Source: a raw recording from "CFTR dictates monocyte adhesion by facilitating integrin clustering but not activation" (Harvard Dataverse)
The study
The authors ask how CFTR, the channel mutated in cystic fibrosis, affects monocyte adhesion and the integrins involved. Flow-chamber recordings were made on three days, with or without the chemokine CCL2 and with 0, 10 or 50 µM CFTR inhibitor.

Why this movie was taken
It is one of many fields collected to compare monocyte behaviour under flow between conditions. Here the cells received 10 µM CFTR inhibitor (compound and timing not recorded) and no CCL2 (inferred from the folder label). The paper describes a chamber coated with P-selectin and ICAM-1. The monocytes' source is not recorded for this assay; other folders use human blood monocytes. The image is transmitted light with DIC-like relief; nothing is fluorescent and integrins are not labelled. Dark bands at top or bottom appear to be channel walls. All 30 raw frames are shown, 0.1 s apart (inferred), 0 to 2.9 s, at about 0.97 µm per pixel (inferred), without registration. Shear stress and time since flow began are unknown. 'Adherence' names the assay, not each cell's behaviour; cell density differs between fields, and so short a clip limits what can be judged.

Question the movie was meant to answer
How do inhibitor-treated monocytes without CCL2 behave on the coated surface under flow?

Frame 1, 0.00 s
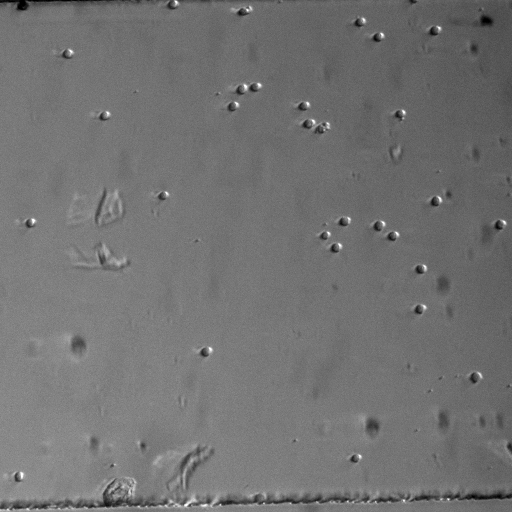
Monocytes in this chamber meet a surface that imitates inflamed endothelium. In leukocytes generally, PSGL-1 on the microvilli binds P-selectin through bonds that form and break quickly, so flow makes a captured cell roll. Integrins, chiefly LFA-1 and Mac-1, then bind ICAM-1. A chemokine such as CCL2 normally signals through CCR2 to shift them to high affinity, which stops the cell and prepares it to spread and crawl. Without CCL2 here, any firm hold would have to come from selectin bonds, basal integrin activity, or activation from another source. The CFTR inhibitor tests whether blocking the channel changes that balance, though only comparison with untreated fields can show an effect.

About thirty cells lie sparsely across the surface, in similar focus, which suggests they are on or close to the coating. Nearly all are compact and round with no visible lamellipodium, so they have not spread; rolling, newly arrested and slowly drifting cells would all look like this. Some sit in pairs or loose groups, perhaps because captured cells help catch others, or by chance. A few carry small attached bodies, possibly platelets or membrane blebs. One still frame cannot separate holding from rolling; displacement over the next three seconds can.

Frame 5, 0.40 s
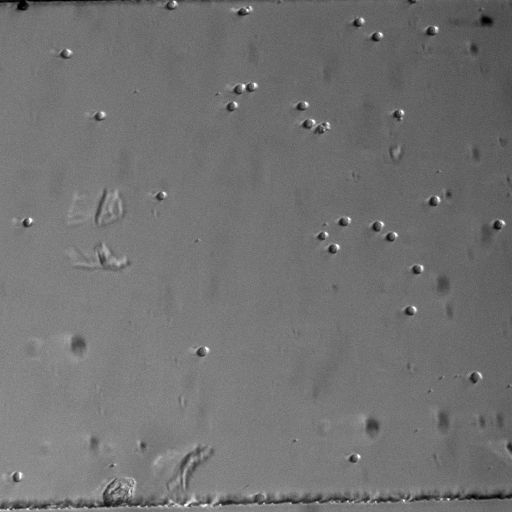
Most of the monocytes are rolling. About two dozen move the same way, presumably downstream, while marks on the chamber floor stay put, so the cells rather than the field are moving. Most advance about 1-4 µm in 0.4 s, roughly 3-9 µm/s, less than half a cell diameter. That slowness probably reflects PSGL-1-P-selectin bonds breaking at the rear as new ones form ahead, although weakly tethered drift is possible because the shear is unknown.

One cell covers about 9 µm, with its largest step, about 4 µm, between 0.1 and 0.2 s before it slows again. A load-bearing tether may have failed and others then caught it.

About five cells stay in place, including two touching neighbours, one of them irregular with attached bodies. Basal integrin-ICAM-1 binding could hold them without CCL2, but so could a long-lived selectin tether; 0.4 s cannot establish firm arrest. Another cell carrying a small attached body still moves, so such bodies do not by themselves mark holding.

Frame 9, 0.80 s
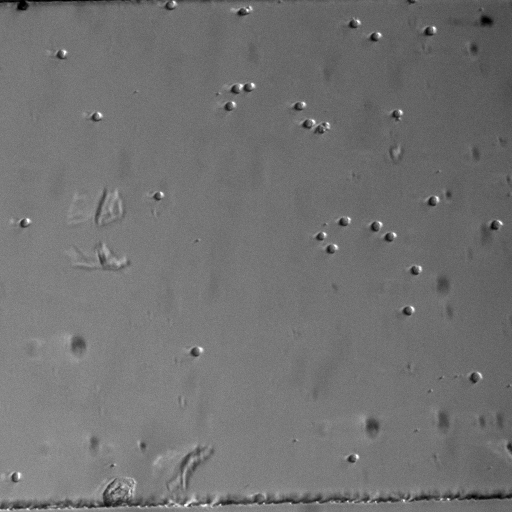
The same two populations persist. Most monocytes keep rolling downstream at about 3-9 µm/s, while about five still hold. No roller has clearly stopped, no holder has let go and no cell has spread, so neither state has visibly converted into the other.

One loose group is informative because its cells share nearly the same local flow. One monocyte stays put while four neighbours advance about 1-2 µm, which suggests that bond number or type differs from cell to cell. The touching pair also holds. Staying in place for 0.8 s makes basal integrin-ICAM-1 binding more plausible, but durable selectin tethers could do the same.

The fastest roller, a solitary cell, covers about 6 µm (15 µm/s) in uneven steps of about 1 to 2.4 µm, as if its tethers are fewer or shorter-lived. On another roller a small knob becomes more distinct at the edge, possibly carried into view as the cell turns.

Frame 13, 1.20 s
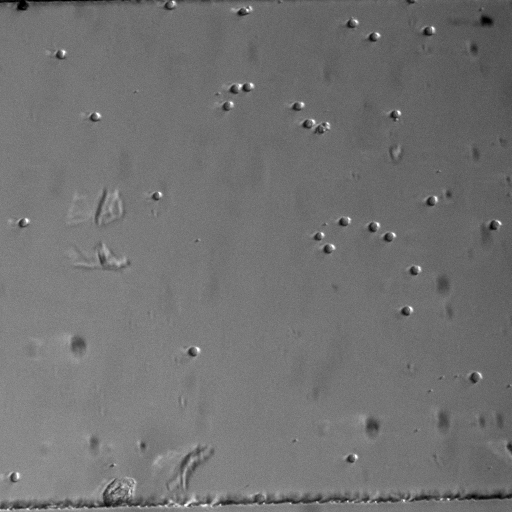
The monocytes keep rolling, but over a narrower speed range. Most advance about 1-2.5 µm in 0.4 s (2-6 µm/s) and none repeats the earlier 6 or 9 µm runs. Fast movers may have gained tethers, though a small fall in shear would slow rollers too, and shear is unknown.

In the loose group, the holder has now stayed put for 1.2 s. Three neighbours advance 2-3 µm, but another covers only about 0.6 µm, half its earlier pace. That neighbour has probably met a denser or longer-lived set of bonds; because it still creeps forward while the holder does not, this is a slowing, not an arrest.

The touching pair and two other cells also hold. Their persistence under flow fits basal integrin-ICAM-1 binding somewhat better than a single brief selectin bond, but multiple selectin tethers remain possible. None has spread, and a second or so is too short to expect it.

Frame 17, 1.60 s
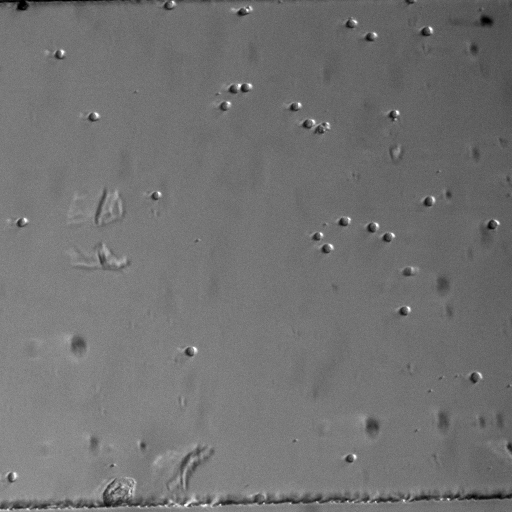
One monocyte shows what happens when rolling bonds fail. It creeps less than 1 µm over the first 0.3 s, then jumps about 5-6 µm downstream in the last 0.1 s, an average near 55 µm/s. It looks stretched along the flow because it moved during the exposure, so this is not spreading. Probably the last load-bearing PSGL-1-P-selectin tether or tethers broke before new bonds formed ahead. The other cells do not lurch with it, which argues against a flow surge. Whether this cell is recaptured or carried off cannot yet be told.

The other rollers continue at about 2-7 µm/s. In the loose group, the holder stays put while its four neighbours advance only about 1-1.6 µm. The touching pair and the two other holders remain in place at 1.6 s. Since a nearly still roller can release abruptly, a short pause alone is weak evidence for integrin-mediated arrest; the longer holds are stronger evidence but remain unproven.

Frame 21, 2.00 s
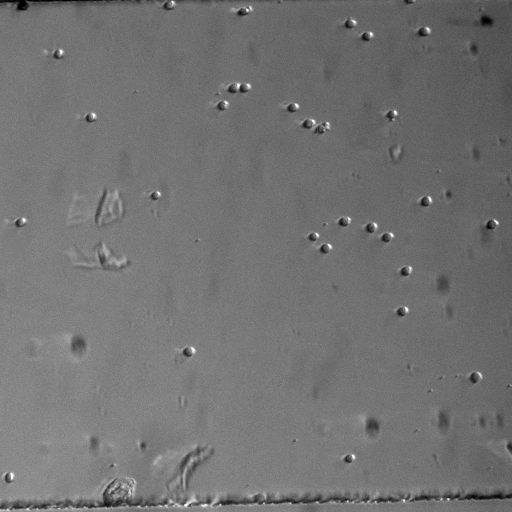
The surface recaptures the monocyte that slipped. By 1.7 s it is compact and sharply outlined again, only about 1.5 µm beyond its blurred position at 1.6 s, and it then creeps about 1 µm through 2.0 s. Its return to a round outline supports motion blur rather than spreading. New PSGL-1-P-selectin bonds probably formed quickly, or an existing membrane tether pulled taut; neither is visible. Braking this fast does not require integrin activation.

In the loose group, the neighbour at the downstream end repeats the pattern on a smaller scale. It advances less than 1 µm until 1.8 s, about 2.7 µm in the next 0.1 s, then slows. The other three advance only about 1.2-1.4 µm in 0.4 s and the holder stays put, so this too looks like a local bond failure rather than a flow surge.

Most other rollers continue at about 2-8 µm/s. The touching pair and two other holders have not shifted, and no cell has visibly spread.

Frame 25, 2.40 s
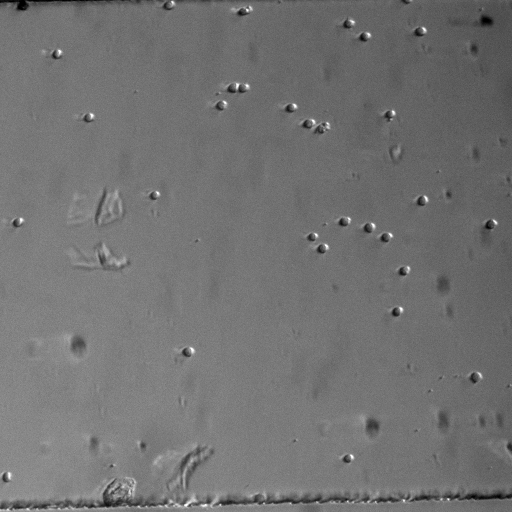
Rolling continues without a large slip. Most monocytes advance about 1-3 µm in 0.4 s, two cover nearly 4 µm, and the fastest covers about 5 µm. The fastest takes its largest step, about 1.8 µm, between 2.1 and 2.2 s and then eases, as if a few bonds failed and others shared the load. Its nearest neighbour does not speed up with it, so a flow change is unlikely.

In the loose group, the downstream neighbour that slipped at 1.9 s now creeps only about 1 µm, so its recapture has lasted. Another neighbour covers about 3 µm, while the holder stays put.

Two cells rolling one behind the other close up: the leader advances about 0.7 µm and the follower about 1.3 µm, bringing their centres to roughly one cell diameter, about 10-11 µm, apart. They near or reach contact yet keep moving, whereas the touching pair still holds, so having a close neighbour does not by itself produce holding. The holders' 2.4 s in place remains compatible with basal integrin-ICAM-1 binding or multiple selectin tethers. No cell has visibly spread.

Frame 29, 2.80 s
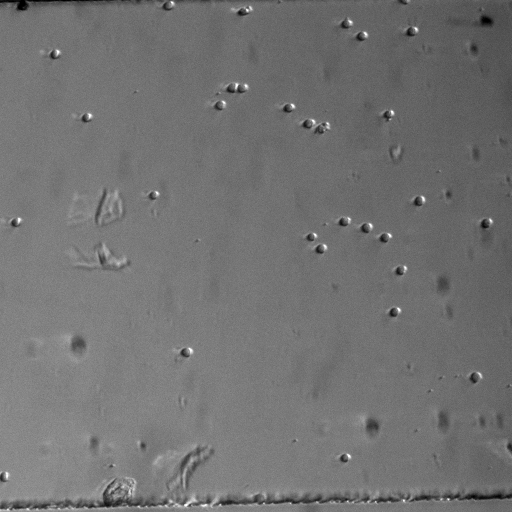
The surface keeps most monocytes rolling and again slows one that slips. That cell, near the upper channel wall, covers about 8 µm in 0.4 s. It speeds up over 0.2 s, takes its largest step, roughly 4 µm, between 2.6 and 2.7 s, and then slows to about 1 µm per 0.1 s, probably because a few selectin bonds failed and others took the load. A cell about 30 µm away, against the wall, rolls on by only about 3 µm, and most other rollers advance 1-3 µm, so the slip is local.

In the loose group, the four rolling neighbours advance about 1-2.6 µm, while the holder stays put. The touching pair and two other holders also remain in place.

Over 2.8 s, these inhibitor-treated cells without CCL2 therefore mostly roll slowly, with occasional slips, and about five hold. No roller has visibly arrested for good, and no cell has spread. Few integrins being in high affinity would fit, but the clip is too short to exclude later arrest, and one field cannot show what the inhibitor contributes.

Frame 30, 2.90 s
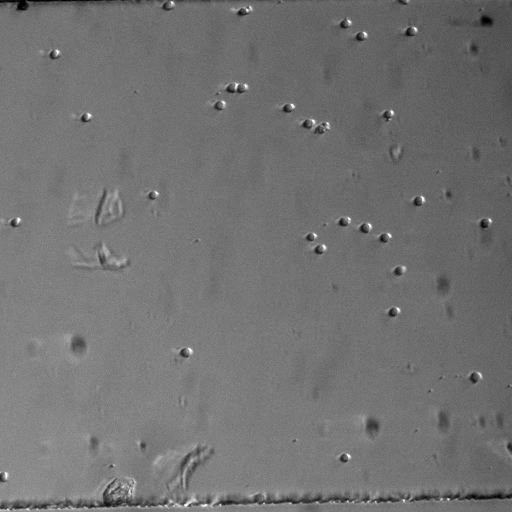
The monocytes barely change in this last 0.1 s, as expected for slow rolling sampled so briefly. Most rollers advance about 0.2-0.7 µm. The clearest movers, including one just upstream of the loose group, cover roughly 1 µm, about 10 µm/s. None makes a large slip, so the selectin bonds probably keep turning over without leaving any cell briefly untethered.

The loose group's holder and the touching pair remain in place, having now resisted flow for the full 2.9 s. Basal integrin-ICAM-1 binding or several selectin tethers could still explain this. The clip ends with these inhibitor-treated cells, without CCL2, mostly rolling, a few holding, and none visibly spread. That fits selectin bonds dominating with little integrin-mediated arrest, but CFTR's contribution can be judged only against untreated and CCL2-treated fields.

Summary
Rolling monocytes are held by brief PSGL-1-P-selectin bonds that break at the rear and re-form ahead, while firm arrest normally needs integrins such as LFA-1 and Mac-1 to grip ICAM-1. Of about thirty cells, roughly 25 moved downstream from 0 to 2.9 s. They covered about 4-25 µm, averaging 1.4-9 µm/s with a median near 5 µm/s. Five held throughout, including the touching pair and one member of the loose group. Motion was uneven: one monocyte jumped about 5-6 µm at 1.5-1.6 s and was caught again by 1.7 s, and another slipped about 4 µm at 2.6-2.7 s. These slips were local, probably failed tethers rather than flow surges, because the typical roller kept its pace and speed changes were not shared between cells. No cell visibly spread, and no roller clearly stopped for good.

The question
Partly answered. In this field, inhibitor-treated monocytes without CCL2 mostly roll slowly, slip occasionally and are recaptured, while about one in six holds. Comparing 0.00 with 2.90 s separates rollers from holders, 1.60-1.70 s shows slip and recapture, and every frame shows compact, unspread cells. This fits selectin-dominated interaction with little integrin-mediated arrest. The bonds themselves are unseen, however, so whether the holders use integrins or durable selectin tethers is open; in neutrophils, P-selectin binding alone can extend nearby β2 integrins within a second (PMC9692129), so holding need not mean a chemokine acted. The field is also not typical of its condition: three other fields with the same treatment are denser, hold about 40-80% of their cells and roll at 2-3 µm/s, and two untreated fields hold about half and roll at a similar 2-3 µm/s. Fields differ too much for this one to say anything about CFTR's effect, which needs many untreated and CCL2-treated fields at matched shear, density and time. Under three seconds is also too short to judge later arrest.

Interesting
1. Some rollers decelerate steadily. A solitary cell covers about 9, 6 and 3 µm in successive 0.8 s intervals, then 2 µm in the last 0.5 s, and one beside the upper wall falls to about 1 µm/s, while others speed up. They may be gaining bonds or approaching arrest, although flow is weaker beside a wall. The slowing is clear, the cause uncertain. Longer tracking with LFA-1, Mac-1 or P-selectin blockade would test it.

2. Two rollers converge until they touch, by about 2.4 s, and both slow to about 2-3 µm/s. The slowing begins before contact, so a stickier patch of coating is as likely as cell-cell adhesion or mutual shielding from flow. Confidence is low with one pair. Mapping rolling speed against position and labelled P-selectin density, and against neighbour distance across many fields, could separate these.

3. Two of the five holders are irregular and carry small attached bodies. If these are platelets, they could strengthen adhesion or activate integrins, but another such cell rolls, so confidence is low. CD41 labelling and platelet depletion would test this.

